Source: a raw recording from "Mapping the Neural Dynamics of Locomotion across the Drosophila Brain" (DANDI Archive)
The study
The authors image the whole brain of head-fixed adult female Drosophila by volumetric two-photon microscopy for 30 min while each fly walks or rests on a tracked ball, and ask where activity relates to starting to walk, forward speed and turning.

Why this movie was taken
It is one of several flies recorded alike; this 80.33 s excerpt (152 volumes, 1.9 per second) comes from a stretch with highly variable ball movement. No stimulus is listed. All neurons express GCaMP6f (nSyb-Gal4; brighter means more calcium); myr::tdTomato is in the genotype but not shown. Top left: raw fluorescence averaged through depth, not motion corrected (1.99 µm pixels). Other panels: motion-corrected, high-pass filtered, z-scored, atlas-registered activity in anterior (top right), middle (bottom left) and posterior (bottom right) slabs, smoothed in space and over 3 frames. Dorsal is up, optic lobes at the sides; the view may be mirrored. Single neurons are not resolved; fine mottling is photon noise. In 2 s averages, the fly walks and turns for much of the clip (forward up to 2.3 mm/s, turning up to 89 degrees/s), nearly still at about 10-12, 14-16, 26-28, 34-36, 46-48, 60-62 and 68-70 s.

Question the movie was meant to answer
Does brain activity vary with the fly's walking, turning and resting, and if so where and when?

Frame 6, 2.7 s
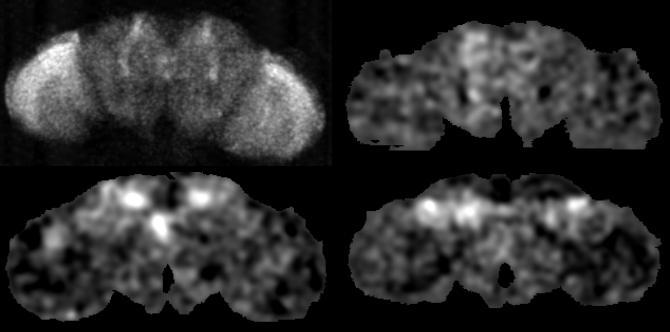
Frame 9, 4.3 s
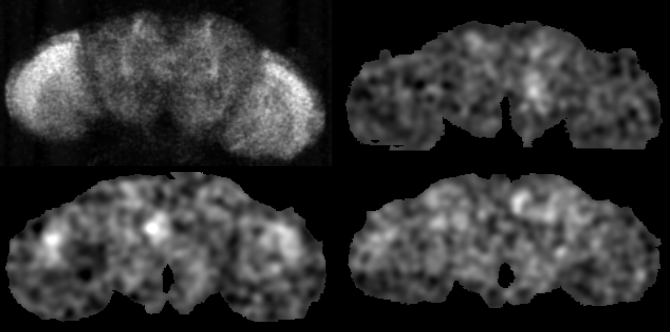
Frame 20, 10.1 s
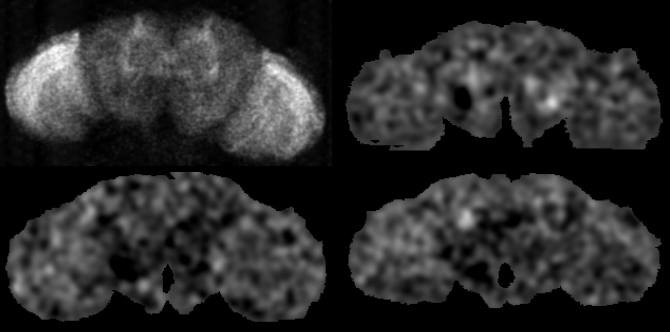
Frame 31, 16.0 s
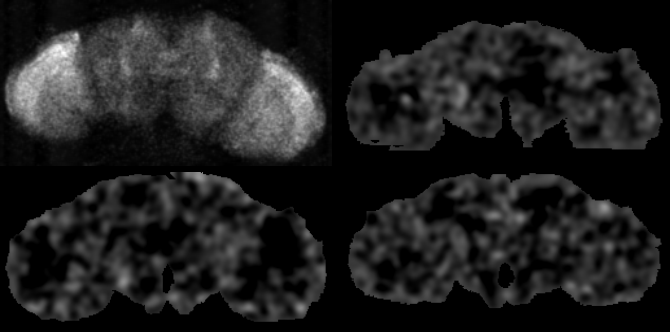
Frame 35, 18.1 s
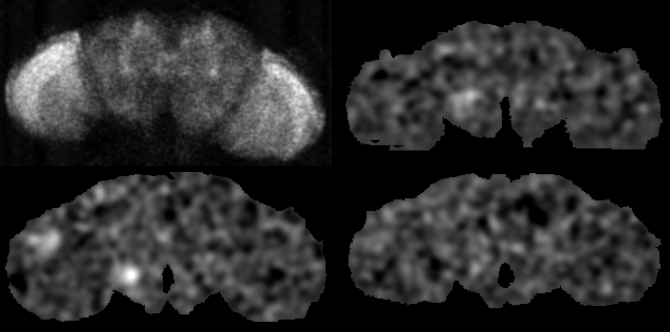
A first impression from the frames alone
A near-midline spot keeps its side within a walking bout and may change it across pauses. A compact group recurs in strong bursts. It lies on side A of the midline at 2.7-4.3, 39.9, 41.0 and 43.1 s, on side B at 49.5-50.0 s after the 46-48 s pause, and close to side A again at 59.6 s. At 54.8 s it stretches into an oblique band beside or across the midline. Keeping one side through two bursts 3 s apart argues against noise. A heading or steering bump in the central complex could hold its place and move when the fly reorients; that identity is a guess. The side change falls between two bursts that bracket a pause, but the switch itself is not seen.

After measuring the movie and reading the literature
Midline brain spot flips sides during walking
In one walking fly, a small patch of activity near the centre of the brain lights up on one side of the midline or the other and sometimes swaps sides without a pause, so the idea that it keeps its side until the fly stops does not hold; whether it signals direction could not be tested.

The tests that would name this signal cannot be run: signed turning, single planes and atlas masks are not supplied, so its cell type and any link to heading are untested.

What is seen, in one fly, is a compact site just off the midline above the oesophagus with two preferred sides. The left-right difference (sd 67.9) exceeds all 8,485 equally spaced pairs elsewhere in the central brain (maximum 55.4), a control that allows for having chosen the site from the same movie. The unregistered raw panel agrees (r=0.84), and the brain moves by about 0.2 px while the sites lie about 20 px apart. Registration or motion is therefore unlikely. Depth averaging over planes 43-63 could merge two structures into one 'moving' spot, and the 3-frame smoothing could turn an abrupt change into an apparent passage.

The first reader's rule fails. Fourteen bursts give side changes in 5 of 7 transitions without a listed rest and 3 of 6 across one. The difference is not significant at any threshold, so pauses show no effect rather than an opposite one. The 48-60 s walking stretch shows B, A, B, A; two of these bursts are weak, but B then A remains at the stricter threshold. Short pauses hidden in 2 s averages cannot be excluded.

The site is weak at rest and its summed activity follows forward speed (r=0.77) and turning speed (r=0.59). The turning relation holds in 6 of 6 flies and exceeds at least 95.8% of other central-brain positions. The near-independent sides do not repeat: 0 of 5 other flies (left-right r 0.54-0.87).

Position suggests the central complex. A directional bump could look like this, and bumps are well described with cell-type-specific imaging. Two fixed, alternating sites could look the same. During the 52-56 s handover a shifted spot fits the two intermediate frames better, two fixed sources fit most later frames as well or better, and noise can exceed the observed shift at the 99% level. The spot did not follow left-right differences in presumed steering regions.

The nearest work opened, PMC10168698, already reports walk-related central-complex components, including fan-shaped body columns, in whole-brain imaging. The source paper could not be opened. What is left is the side sequence of one site in one fly: a new case of a known kind. Regressing unsmoothed left-right position on signed ball heading over the full 30 min would decide its meaning.

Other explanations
1. Fixed left/right sites (noduli or fixed columns) alternating, about 25%, also part of the 60%. For: two preferred sites; two sources fit most of 52-56 s; |A-B| rises with turning speed (r=0.54), though more with forward speed (0.62). Against a turn-direction cause: A-B does not follow left-right differences in the presumed lateral accessory lobe (r=0.04, p=0.78) or ventral sites (r=0.21, p=0.10), which follow each other here (r=0.52, p=0.008). Posterior and superior pairs gave r=0.30 (p=0.06) and 0.22 (p=0.07, 0.11). That those sites carry turn direction is presumed.
2. General walking signal with chance asymmetry, about 20%: explains the other flies best, not the uncorrelated sides here.
3. Non-central-complex tissue merged by the depth average, about 15%: the slab averages planes 43-63, so the two sides may lie at different depths.
4. Motion or registration, about 3%: a check and the raw panel speak against it.
5. Noise, about 2% for the strong bursts; plausible for weak ones (65, 79 s) and for the 5.6 px drift at 2.7-4.8 s.

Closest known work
PMC10168698 (nearest; passages opened): whole-brain imaging of walking flies including pan-neuronal lines. Same: fan-shaped body columns, PB-EB, ellipsoid body and noduli components, most central-complex ones rising at walk onset. FBcol showed little lateralization in spontaneous turns. What is left as new: the burst-by-burst side sequence of one midline site in one fly.
PMC10881393 (opened): FC2 bump shifts along the left-right axis of the fan-shaped body and EPG bump tracks heading; cell-type-specific, virtual reality, signed heading.
PMC10881397 (opened): PFL2 bump moves with turns; amplitude high at high rotational and low forward speed, unlike the positive forward-speed relation here.
PMC10705278 (opened): PFN bumps and left/right noduli intensities; supports the paired-site rival.
PMC13558081 (opened): EPG and FC2 bumps during odour tracking.
PMC10495430 (opened): whole-brain imaging; midline cells near central-complex types; no bump in the passages read.
PMC10759448: not available.

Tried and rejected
Side changes confined to pauses: not supported, and the opposite rule is not shown either (Fisher p 0.59-1.0). Brain displacement: rejected. Processing alone: rejected, raw panel agrees. Left-right difference in presumed lateral accessory lobe as proxy for turn direction: no relation in any of 6 flies; superior pairs gave nominal hits of inconsistent sign in three other flies (r=0.47, p=0.008; r=-0.31, p=0.008 and r=-0.23, p=0.04; r=-0.23, p=0.03), uncorrected for many tests and not used. Travel versus two fixed sources: unresolved. One-sided alternation as a general feature: not found in five other flies. Noise windows for the position test came from the posterior slab because none fitted in the middle slab.

